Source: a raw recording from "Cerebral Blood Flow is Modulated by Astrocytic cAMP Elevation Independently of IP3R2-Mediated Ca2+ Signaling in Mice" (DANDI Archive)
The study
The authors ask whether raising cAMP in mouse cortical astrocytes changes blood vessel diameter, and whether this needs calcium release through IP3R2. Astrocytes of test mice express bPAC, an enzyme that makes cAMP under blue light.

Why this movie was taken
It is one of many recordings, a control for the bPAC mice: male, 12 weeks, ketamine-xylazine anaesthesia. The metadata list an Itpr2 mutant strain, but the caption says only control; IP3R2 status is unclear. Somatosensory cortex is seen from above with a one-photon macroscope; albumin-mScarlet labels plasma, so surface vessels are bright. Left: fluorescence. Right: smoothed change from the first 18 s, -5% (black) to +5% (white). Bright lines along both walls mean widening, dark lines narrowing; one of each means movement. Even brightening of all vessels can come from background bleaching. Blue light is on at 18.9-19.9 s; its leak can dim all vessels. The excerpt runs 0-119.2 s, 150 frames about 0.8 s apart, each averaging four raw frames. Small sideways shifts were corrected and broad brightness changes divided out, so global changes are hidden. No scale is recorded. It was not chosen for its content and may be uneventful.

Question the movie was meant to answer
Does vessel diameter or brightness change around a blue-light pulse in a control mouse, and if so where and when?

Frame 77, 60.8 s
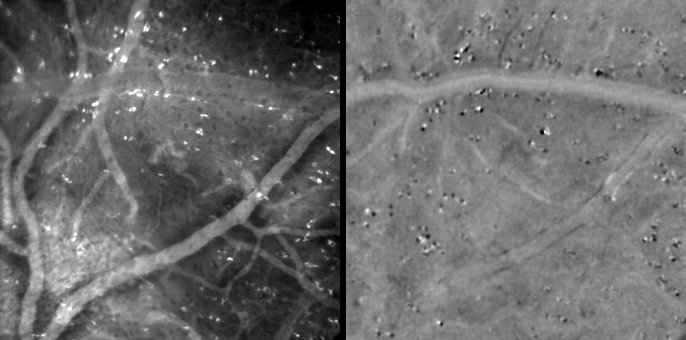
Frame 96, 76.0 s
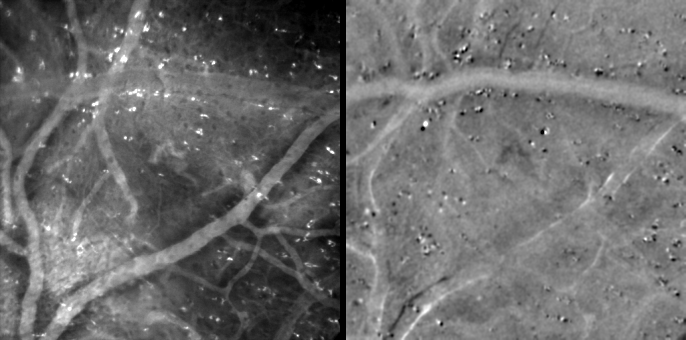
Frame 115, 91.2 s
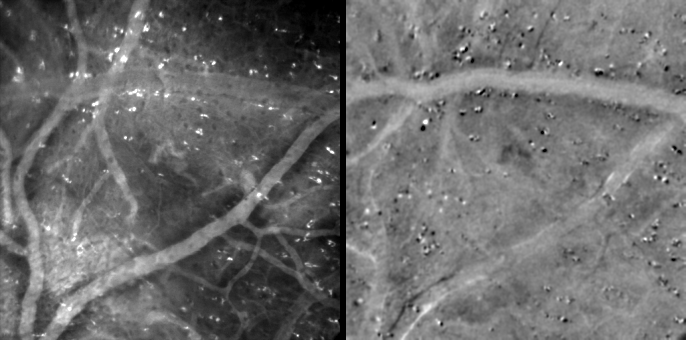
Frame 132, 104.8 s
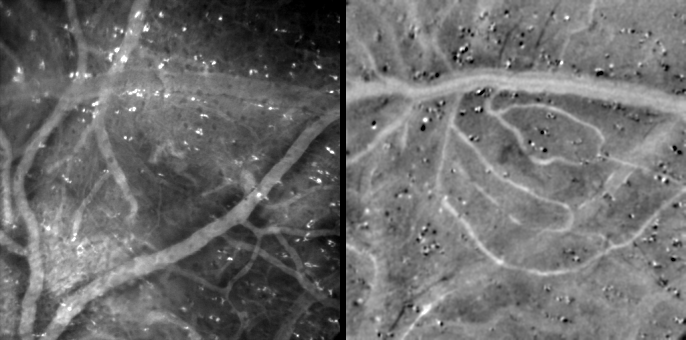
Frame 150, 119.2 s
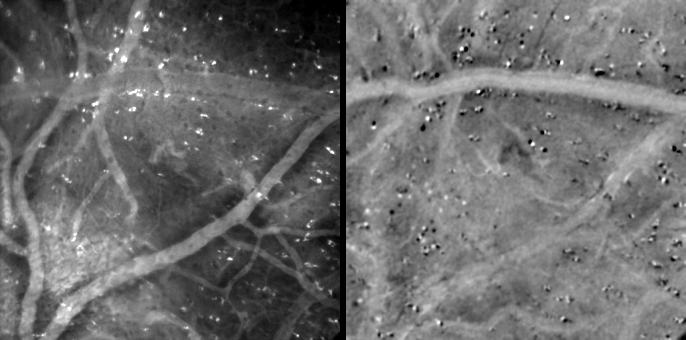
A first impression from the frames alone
Several separate venule trees on one side of the dural vein receive plasma-rich blood almost together, twice. Seen: at least three loops or trees that are faint for most of the movie brighten at 97.6-98.4 s, fade, then brighten as nearly continuous lines from 104 s and clear by about 112 s. Tributaries on the opposite side of the dural vessel show no comparable jump. Known: labelled plasma brightens when fewer red cells occupy the lumen. Inference: near-simultaneous arrival in separate loops, limited to one side, points to a shared supply such as one dural arteriole whose red-cell delivery falters (plasma skimming, a brief leukocyte plug or a tone change), rather than a whole-body event. The notes describe the filling and the upstream-first order but not the one-sided territory. Neighbouring loops could still have lit together by chance.

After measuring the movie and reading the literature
One vessel tree briefly fills with plasma, twice
In one control mouse, a branching set of fine surface vessels, probably in the brain's outer covering, twice brightened for a few seconds as if filled with blood holding fewer red cells; the branches meet at one visible point, so they are one tree and not several separate ones.

Missing tests first: no red cells were imaged, branch width was not resolved, and the source of the inlet lies outside the frame. The cause is therefore untested.

The two events are real. Fine vessels between the broad dural vessel and the diagonal trunk brighten in frames 123-125 and 131-140. The mean of five branches passes five robust SDs only in those frames, reaching 25 SD, while avascular lines stay flat. Processing could not easily produce this: the division of broad brightness acts on wide areas, the fluorescence panel shows the same course, and there is no image shift, focus jump or repeated frame. Four-frame averaging and 0.8 s sampling blur the timing. The excerpt ends at 119.2 s, so later recurrence is unknown.

The 'separate trees' are one tree. When lit, two feeders can be followed to one node at the right edge. In event two, both rise and clearing start nearer this node in five of five branches (p=0.0002 each by within-branch permutation). In event one the order is weaker (p=0.03) and absent in two of three branches with enough points. The outflow brightens only the lower side of the dural vessel, about as long as the tree is lit. A shared inlet is thus seen, though ordinary fluctuations in the branches are only weakly shared (correlations 0.14-0.49).

One-sidedness holds in these frames but is weak evidence. Seven of seven opposite-side tributaries stay within 1.3 SD in frames 132-134, yet they brighten on their own at other times. Against a strict territory, a left loop not visibly joined to the tree had its largest rise in event two, the only one of 12 non-tree traces to do so. Chance is possible.

Fewer red cells in the plasma is the likely signal, because red cells look dark in this label and the outflow is layered. Widening may add to it. Dural location and arteriolar inlet are inferred.

The behaviour is not unique. Connected branches light together in three of five other movies by eye, and four of five pass a shift test for joint lighting, including one bPAC movie; one could not be tested. A common inlet was traced only in the main movie. The events come 78 s and later after the pulse, so nothing ties them to light.

The source paper was not found. Uneven, fluctuating red-cell distribution at forks is known; PMC9270315 is the nearest paper opened. What is left is a clear wide-field case of a known kind.

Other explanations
1. Focus shift or bleed-through (<2%): no sharpness or position jump, avascular lines and upper dural wall flat, fronts travel. 2. Branches widening together (about 10%): width not resolved, so not excluded; against, a bright stream appears downstream inside the dural vessel. 3. Chance coincidence of separate trees (<2%): visible node, two joint events, lit fraction 0.46 against 0.14. 4. A wider slug reaching beyond this tree (about 8%): for, the left loop in event two; against, 7 of 7 opposite-side tributaries flat and the left loop absent from event one. Coincidence is plausible as 12 non-tree traces were looked at. 5. Response to blue light (<3%): first event comes about 78 s after the pulse, in a control; other movies have joint lighting at unrelated times.

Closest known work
Nearest opened: PMC9270315 (passages): models in which plasma skimming and haematocrit-dependent resistance give self-sustained flow and haematocrit oscillations, citing in vivo observations; same mechanism class, but modelled, and neither meningeal nor two isolated events. PMC6750893 (passages): cortical networks; phase separation at forks makes haematocrit uneven; analysis is time-averaged. PMC12340613 (passages): transient capillary stalls in mouse cortex, which can disturb haematocrit nearby; here flow seems to continue through a whole tree. PMC9606131 (passages): the albumin label; red cells appear dark in labelled plasma. PMC10487464 (passages): thinned-skull macroscope with the same label; passages concern arteriole diameter. PMC11480766 not opened (abstract): red-cell lingering and haematocrit partition. What is left as new: only a direct wide-field view of one episode crossing a whole meningeal-looking tree.

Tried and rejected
Splice or instantaneous artefact at frames 140-141: inlet segments clear about a frame before outlet segments. Link to the neighbouring pial trunk: its trace is flat or slightly negative in event two. Standing coupling between branches: 0.14-0.49 in frames 1-120 against 0.78-0.90 with the events included. One-sidedness as proof of shared supply: weak, as opposite-side vessels have their own events. First polylines for some opposite-side tributaries missed the vessels and were redrawn. Speeds from a check rested on estimated branch offsets, so the order was retested within branches. Frame 97 also passes the network-wide test in the main movie, without the tree rising; it coincides with peaks in the pial trunk traces, likely movement.

